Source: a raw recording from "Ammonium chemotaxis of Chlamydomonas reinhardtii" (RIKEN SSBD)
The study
Petri dish assays of ammonium chemotaxis in this swimming green alga, comparing wild-type strains, motility, phototaxis and ammonium-transport mutants, and AGG1 transgenic lines. Cells lie in ammonium-free liquid about 2 mm deep between two 20 mm agarose blocks, one with 21 mM NH4Cl and one with none; a gradient develops by diffusion over 24 h. Cells can also divide.

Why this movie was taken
One of three similar recordings of strain CC-124 (agg1-) at low density (protocol 10^5 cells/ml), kept dark between photos. Colour photos from above show four dishes (2 by 2). Each has a bottom block and another at the top (both left dishes), left (upper right) or right (lower right). The bottom block is inferred, not labelled, to be ammonium-free and the other the source; one left dish might be a no-ammonium control. Green is the algae's own pigment and reflects local cell density; single cells are not resolved. Frames 1, 2, 3, 5 and 9 are at 0.0 (setup), 3.1, 5.9, 12.4 and 24.1 h; the others are black (no photo). About 240 µm/pixel (estimated). Dishes were cropped, centred and rescaled; small shifts remain, and exposure, tint and glare vary.

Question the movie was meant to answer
At low density in the dark, does the distribution of cells change relative to the blocks over 24 h, and if so where and when?

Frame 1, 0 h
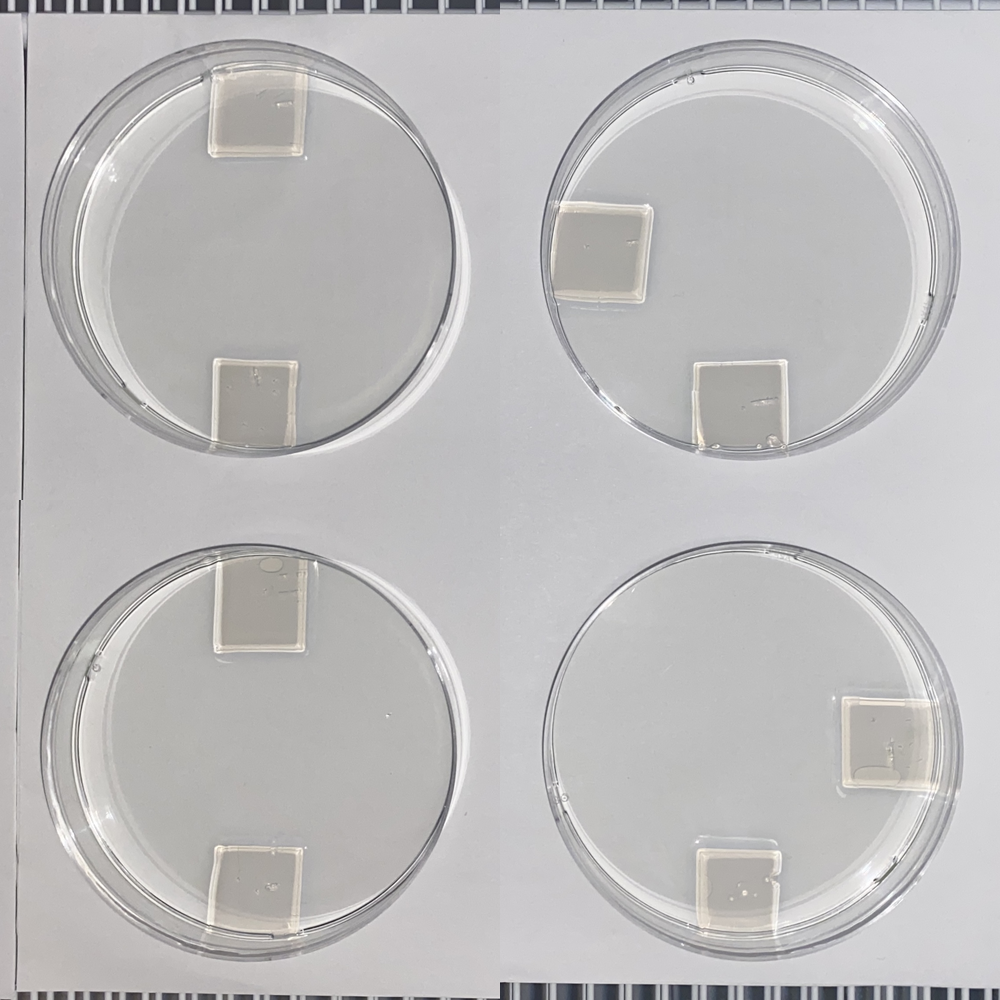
Each dish holds a thin layer of *Chlamydomonas reinhardtii*, a single-celled alga about 10 µm across that swims at roughly 100 µm/s by beating two cilia. Ammonium is its preferred nitrogen source, and CC-124 is known to carry nit1 and nit2 mutations that prevent growth on nitrate, so finding ammonium should matter to it. In other work, vegetative cells and dark-held pregametes swim toward ammonium, and the response is lost only when nitrogen starvation and blue light together produce mature gametes (PMC4844308). Darkness should therefore help preserve the response. CC-124 also swims away from light, which dark incubation should largely remove as a competing cue.

One block per dish presumably releases ammonium. Diffusion alone would carry it only about 2 cm in 24 h, so the steepest gradient should stay near the source, while swimming cells could range farther. The changed block positions help separate attraction to a source from a fixed directional bias.

At setup, the liquid is evenly pale in all four dishes, with no green accumulation beside any block or along the rims. At 10^5 cells/ml in 2 mm of liquid, there is probably too little chlorophyll to see, so cells are either evenly dispersed or not yet added; this frame cannot tell which. The baseline is therefore no detectable cell pattern. Any later green patch could reflect swimming, settling or division.

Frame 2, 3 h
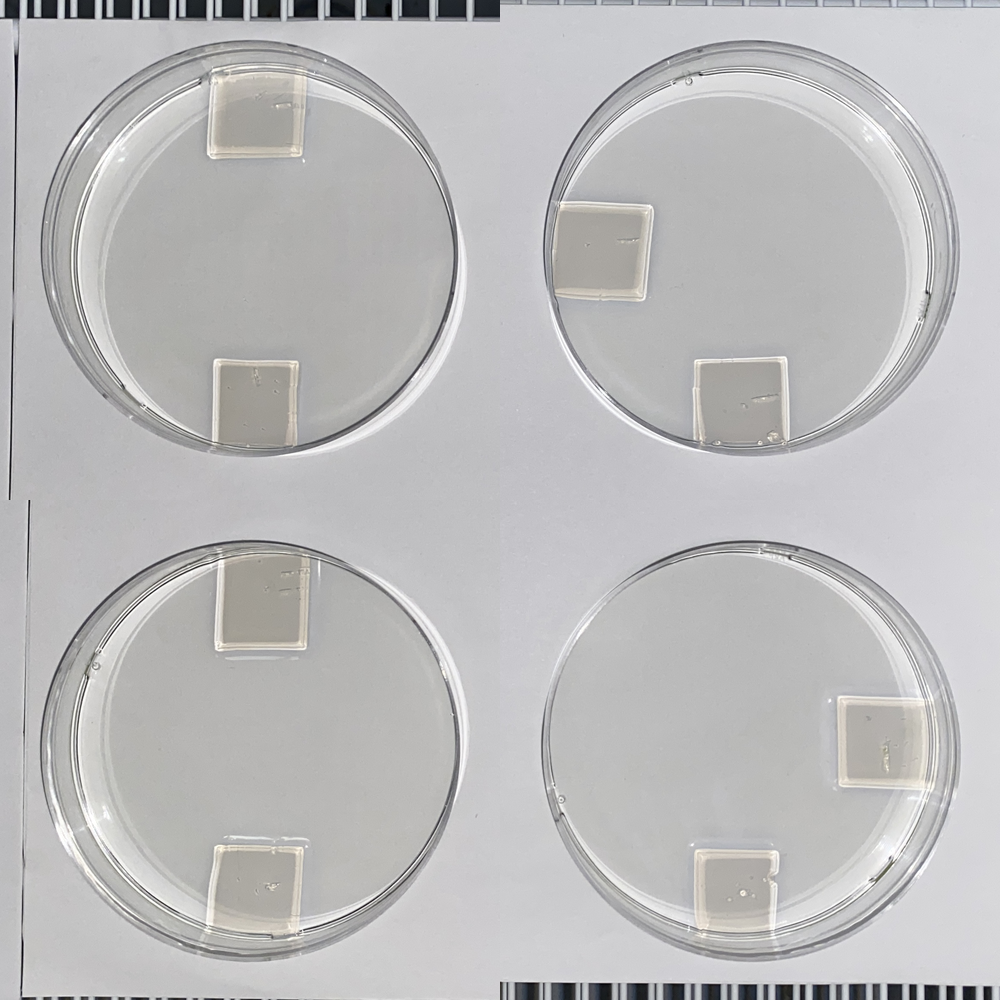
The cells have not built up enough anywhere to show clearly by about 3 h. The liquid is still evenly pale in all four dishes, and neither block in any dish has a green margin that the other lacks. A rim mark in the dish with the right-hand block was already there at setup but has become olive. A few cells may have lodged there, though shadow at that spot could look olive without them, so I would not count it as clear gathering.

Ammonium has probably spread only 6-7 mm from its source by now, so most of each dish likely has little gradient to follow. Cells in that zone may already be biasing their swimming, because a severalfold enrichment of such a sparse suspension could still hold too little chlorophyll to see. The result rules out rapid, dense gathering but not weak chemotaxis. It also gives no sign of clumping or of a drift toward one side, though cells settled evenly on the bottom would look the same.

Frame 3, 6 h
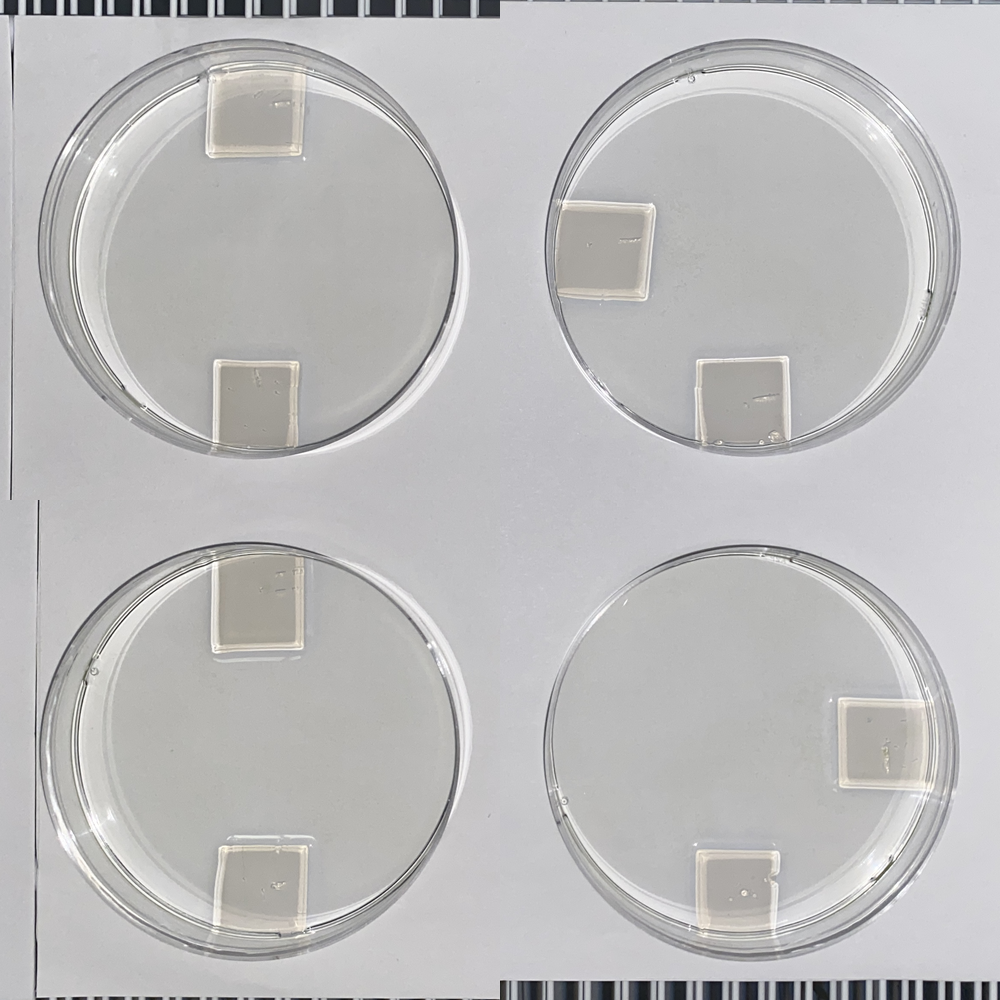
Cells may be starting to collect off the open face of the movable block at about 6 h. In both right dishes the liquid within about 1-2 cm of that face has turned finely mottled, with darker, faintly chlorophyll-tinted specks that were not there at 3 h. The bottom blocks show far fewer, and the left dishes show no clear mottling. Loose clumps or small sinking plumes of cells would look like this, and a source's gradient should be steep there. Camera processing could exaggerate such texture, so this is only a tentative sign. No block yet has a distinct green margin at the wall, and the slightly greener cast shared by all dishes falls within exposure and tint variation, so I would not read it as growth.

Ammonium has probably spread about 9 mm by now. In a lane assay with wild-type CC-125 at ten times this density, accumulation toward ammonium peaked at around 6 h (PMC11621555), so a response at this time is plausible. Detection may limit what shows: at the protocol density, cells would cover only 1-2% of the dish area, so a two- or threefold enrichment could easily escape notice. The evidence argues against strong early accumulation, but favours a weak bias beginning near the movable block.

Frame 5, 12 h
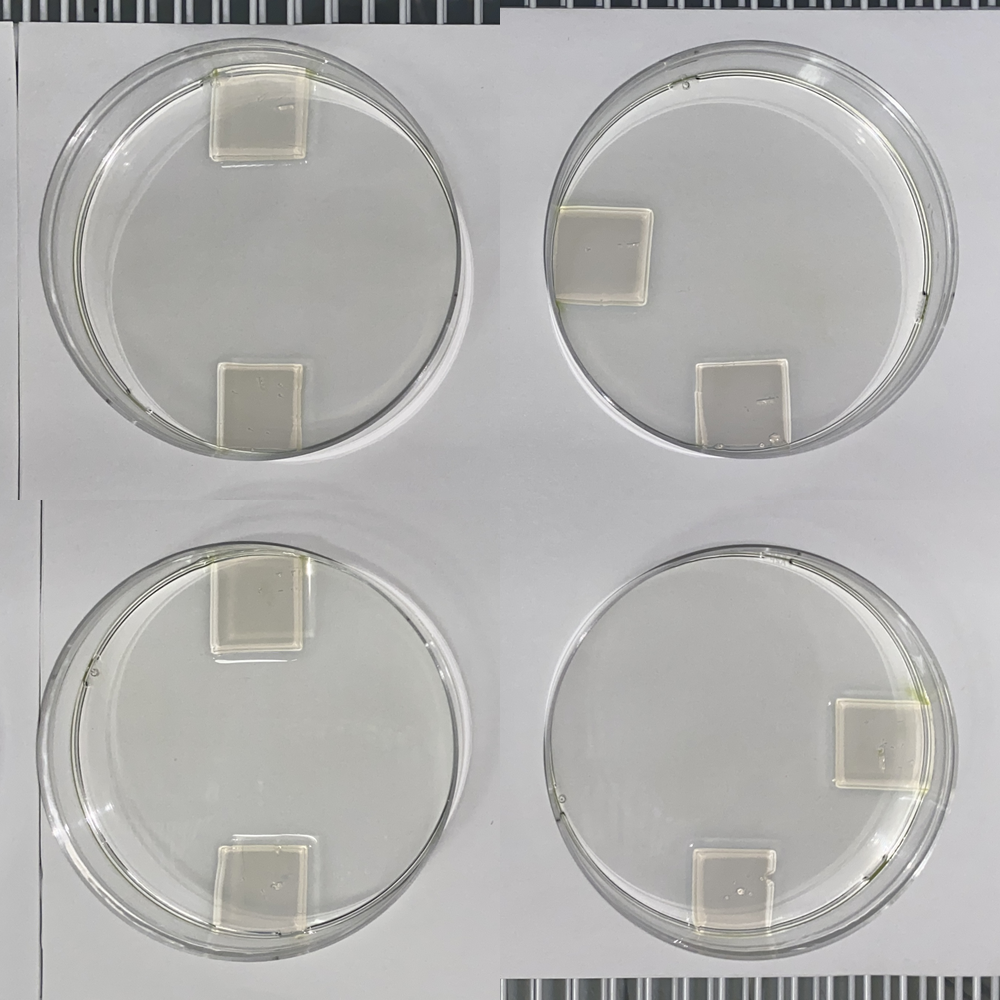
The cells are now gathering beside the movable block in every dish. Small chlorophyll patches have appeared since 6 h where that block meets the wall, strongest at the upper corner of the right-hand block. No comparable patch shows at the bottom blocks, only a faint tint behind one in a left dish. Because the patches follow the block from top to left to right, attraction to a source explains them better than a fixed drift. Both left dishes show it, so neither looks like a clear no-ammonium control. The mottling off the open face in both right dishes has gone; if it was cells, they have dispersed or moved on, perhaps to the wall.

Ammonium has probably spread about 13 mm by now. The narrow corners probably hold cells through their geometry and meniscus, while ammonium biases which corners fill. Geometry may also matter alone: the rim mark below the right-hand block looks greener, so the tint seen there at 3 h may have included cells. Local division could add to the patches, but the open liquid remains pale, so only local enrichment is visible.

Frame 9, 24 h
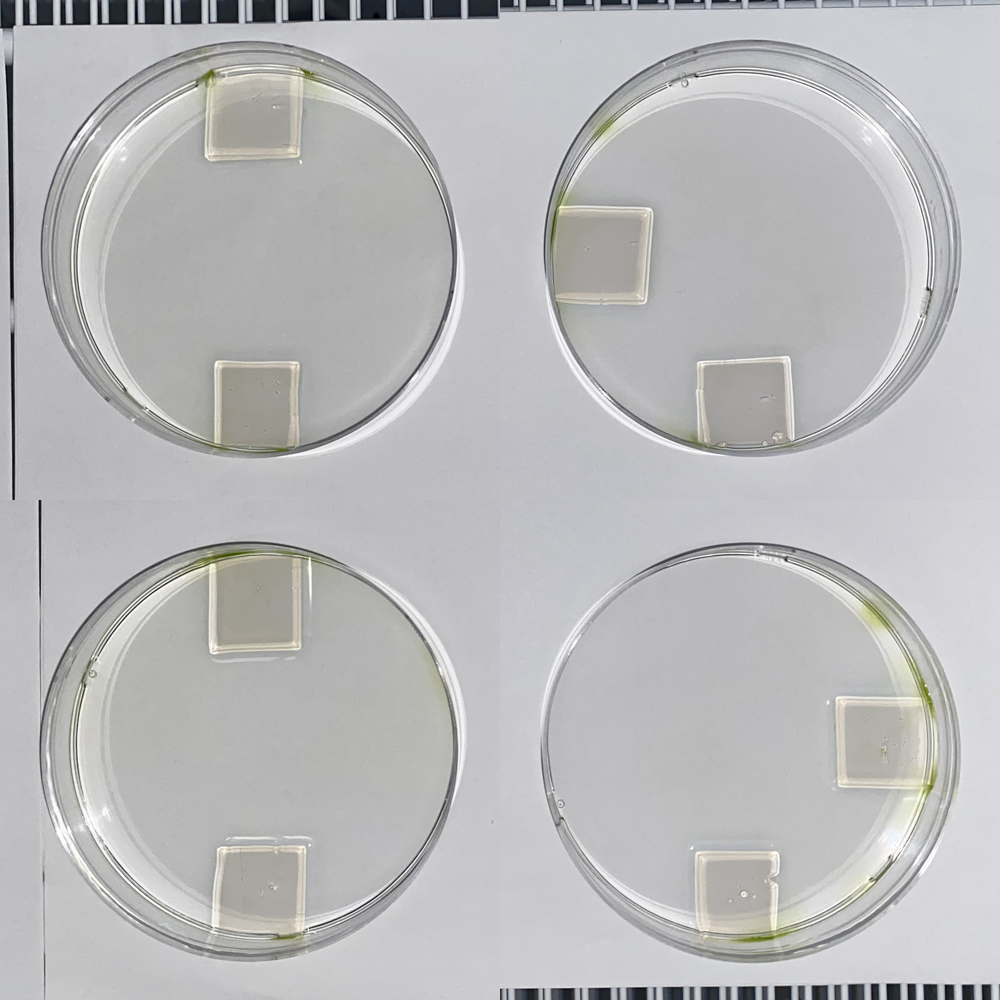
The cells have gathered much more over the last 12 h, mostly along the wall and no longer only beside the movable block. Chlorophyll has deepened where that block meets the wall in every dish. Cells also now line the wall behind each bottom block, most densely in the dish with the right-hand block, and form rim patches away from both blocks in three dishes.

The movable block still has the advantage: its stretch of wall carries more chlorophyll than the bottom block's in three dishes, while the two are closer to level in the dish with the right-hand block. Attraction to a source therefore remains a good explanation for the bias, but not for every patch, and a no-ammonium left dish cannot be excluded. Ammonium has probably spread about 19 mm. It could be reaching the bottom blocks in the right dishes, where the gap is about 20 mm, but hardly in the left ones, where it is nearly 50 mm. Upward swimming into the meniscus and trapping in corners probably hold cells wherever wall and agarose meet, with ammonium biasing where and when they gather. Division may add cells, but the open liquid stays pale, so general growth is not evident.

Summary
*Chlamydomonas* cells swim with two cilia and can bias their swimming along chemical gradients, so an ammonium source could redistribute them without growth. At setup and 3 h the liquid stayed evenly pale, so any enrichment was below what chlorophyll could show. At 6 h, faint mottling off the open face of the movable block in both right dishes may have been loosely collecting cells; it was gone by 12 h. Between 6 and 12 h, cells formed the first clear small patches where the movable block meets the wall, in all four dishes. Between 12 and 24 h these patches deepened and spread along the wall. Cells also appeared behind the bottom blocks and, in three dishes, at rim sites away from both blocks.

Ammonium probably spread slowly by diffusion, so a growing gradient may have biased swimming, while corners and the meniscus probably held arriving cells. At the protocol density, the whole population would form a single layer of only about 1 cm². Visible green covers roughly 1-2.5 cm² in three dishes and 3-4 cm² in the one with the right-hand block, so redistribution alone would need to draw in much of the population or cover those areas sparsely. Division may have added cells, but this movie cannot separate the two.

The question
The distribution does change. Cells gather clearly between 6 and 12 h, first at the wall corners of the movable block (12 h frame). By 24 h they also occupy walls behind the bottom blocks and parts of the rim, leaving the open liquid pale. The frames at 0 and 3 h show no clear gathering, apart from an ambiguous rim tint; the 6 h frame adds only the tentative mottling.

The movie answers where and when clearly at the scale of visible patches, with onset of wall patches known only to within about 6 h. It supports attraction to the movable block: that block leads in all four dishes at 12 h and in three at 24 h, with the fourth closer to level. It supports ammonium as the cause only partly, because patches also form elsewhere and the source and any control dish are unlabelled.

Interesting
1. Lasting patches form at walls, not at the block faces toward open liquid, where a source's gradient should be steep; only the brief 6 h mottling lay there. The same mottling appears at 6 h in one of two sister recordings. Cells may collect off the face and then move to the wall, where respiring cells in the dark may seek oxygen at the meniscus, or swim upward and become trapped. I am sure of the wall location, not the cause. Moving blocks to mid-dish, or using cilia-less mutants, would test this.

2. In both right dishes, a rim patch forms roughly 20-25 mm along the wall from the movable block, on the side away from the bottom block. Similar patches appear in the right dishes of one sister recording. They could mark a gradient edge or a convective cell plume. Ammonium mapping and side-view imaging would help.

3. Clear wall patches wait until after 6 h here, but in one dish of a sister recording a tint behind the top block shows by about 3 h. The delay could reflect slow diffusion, detection limits or a changing response. A circadian rhythm in chemotaxis is reported elsewhere. My confidence in any one is low. Starting assays at different circadian times and imaging chlorophyll fluorescence hourly would separate them.

